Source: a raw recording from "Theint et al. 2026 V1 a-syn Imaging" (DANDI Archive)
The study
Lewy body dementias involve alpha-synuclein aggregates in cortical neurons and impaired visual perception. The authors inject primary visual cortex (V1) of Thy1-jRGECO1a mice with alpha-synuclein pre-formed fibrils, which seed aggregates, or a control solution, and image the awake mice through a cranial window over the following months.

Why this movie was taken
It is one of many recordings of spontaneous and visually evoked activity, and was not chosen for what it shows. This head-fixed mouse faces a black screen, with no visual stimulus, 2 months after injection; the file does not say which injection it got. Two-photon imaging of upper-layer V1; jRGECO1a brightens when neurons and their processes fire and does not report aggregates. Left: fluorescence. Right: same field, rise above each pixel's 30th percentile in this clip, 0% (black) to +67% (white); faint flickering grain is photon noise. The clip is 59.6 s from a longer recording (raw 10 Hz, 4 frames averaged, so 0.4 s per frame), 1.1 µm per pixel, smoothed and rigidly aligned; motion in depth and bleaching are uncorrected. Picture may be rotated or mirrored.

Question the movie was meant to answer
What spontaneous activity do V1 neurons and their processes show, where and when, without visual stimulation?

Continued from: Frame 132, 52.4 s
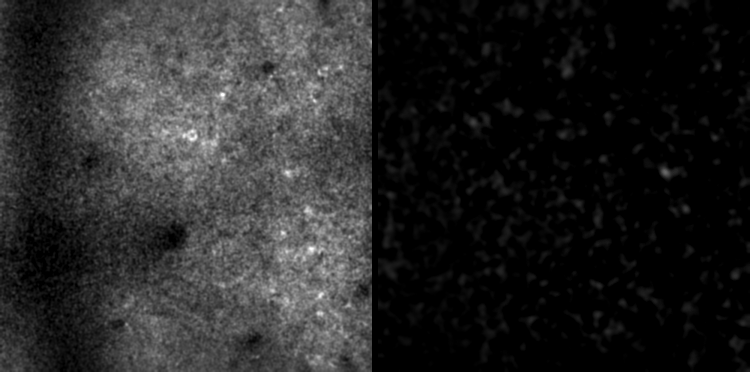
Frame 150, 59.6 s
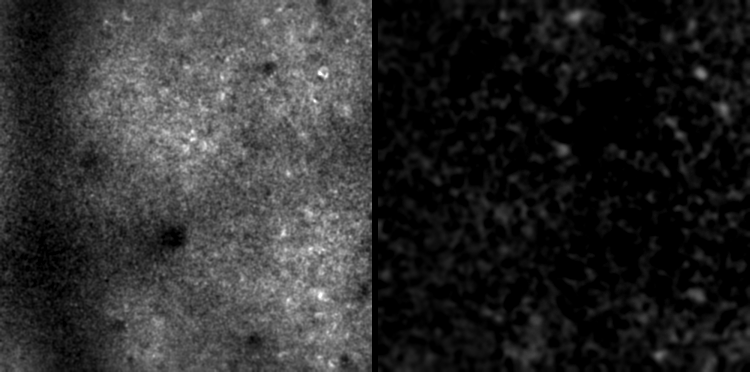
V1 makes one more modest, selective recruitment, then cells fire in ones and twos as the clip ends. The ring-shaped soma that was quiet at 38.0 s fires at 52.8 s. At 53.6 s about eight separated structures are raised, from the upper border to a lower-half cell that responds most strongly, with mild neuropil signal around it. This fits brief shared input, though a group of this size could also be chance overlap, and the ring-shaped soma is back near baseline.

By 54.8 s nearly all signal is gone. The mesh falls below its trend, but so does the shadowed band (about 5%). The ring of the same soma is faint but still present, so the plane has not clearly changed. A beaded pair rises at 57.2 s beside a fine chain, probably a process. A mid-field cell fires strongly at 57.6 s, and a lower-half cell flares at 58.0–58.4 s with one companion at first, then alone. At 59.2 s a small group is raised, led by an outer and a mid-field cell, and by 59.6 s an outer upper-field soma with a clear ring is only modestly raised.

Across the minute the whole field, shadowed band included, fades by about 8%, so late frames sit lower against the clip-wide baseline. Spontaneous activity is mostly sparse and staggered, with occasional wider events. Nothing here identifies the injection.

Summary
In this awake mouse, upper-layer V1 neurons, probably mostly pyramidal cells, fire in brief, staggered bouts with no visual stimulus, each raising jRGECO1a calcium in a soma or process. Strong bouts last about two frames (0.8 s). Early activity passes between separate cells (0–2.8 s), then a local upper-field cluster stays active for about a second (3.6–4.4 s). The widest recruitments, at 11.2 and 16.4 s, involve more cells than independent firing would give; smaller ones follow at 33.2, 42.4 and 53.6 s. At 12.0 s one soma near the upper border peaks as its neighbours decline, so cells keep their own time courses.

One upper-field neuron fires in about fifteen bouts through the clip, at 19.6 s with a thin process, probably a dendrite. Neuropil rises locally with the cluster at 4.0–4.4 s and with the group at 15.6–16.8 s. The field-wide flashes and dips (20.0, 20.8, 38.8, 44.8, 54.8 s) also appear in the shadowed band and vessel interiors, so they are probably mostly changes in collected light; part of the 38.0 s dip in the upper field may be neuronal. Fine tissue texture stays stable, so brief depth shifts are not needed to explain the onsets and lulls.

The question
The movie answers this partly. Spontaneous activity is mostly sparse, lasts about one to a few frames, and often recurs in the same cells. It occurs in compact structures across the upper and lower fields, several of them clearly ring-shaped somata. Isolated or near-isolated activity is clearest at 18.0, 45.6 and 58.4 s; local co-activation at 3.6–4.4 s; wider events at 11.2 and 16.4 s, with 33.2 and 42.4 s less certain. Process activity is best seen at 19.6 s, with a weaker example at 32.8 s. Most single-frame losses are compatible with the sensor, whose signal halves in 0.11–0.18 s in V1 of anaesthetised mice of these lines (PMC6181368). Small axial motion, which affects fine processes more than somata (PMC7318612), cannot be excluded. One clip of unknown injection cannot show an effect of alpha-synuclein.

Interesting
First, the dominant upper-field neuron fires within a wide group at 16.4 s but almost alone at 18.0 s, and at 15.2, 32.0 and 42.0 s it fires together with a ring-shaped soma about 55 µm away. Private excitability and a small shared input may both matter. I am fairly confident that the bouts are separate, less so that the pairing is more than chance. The full recording, with pair correlations tested against shuffled timing, would settle it.

Second, neuropil in the upper outer region is still raised at 16.8 s after most somata fade, without the same rise elsewhere. This could be subthreshold or long-range axonal input. Confidence is moderate that the rise is local, low on its source. Axon-targeted sensors would separate these.

Third, the field-wide brightness changes are hard to assign. V1 neuropil does fluctuate coherently over 200 µm (PMC5519560), but here shadow and vessels change as well. A link to movement is a guess, and in darkness layer 2/3 excitatory cells respond little to locomotion (PMC5030095). A calcium-independent second colour with running, pupil and face recordings would test it.

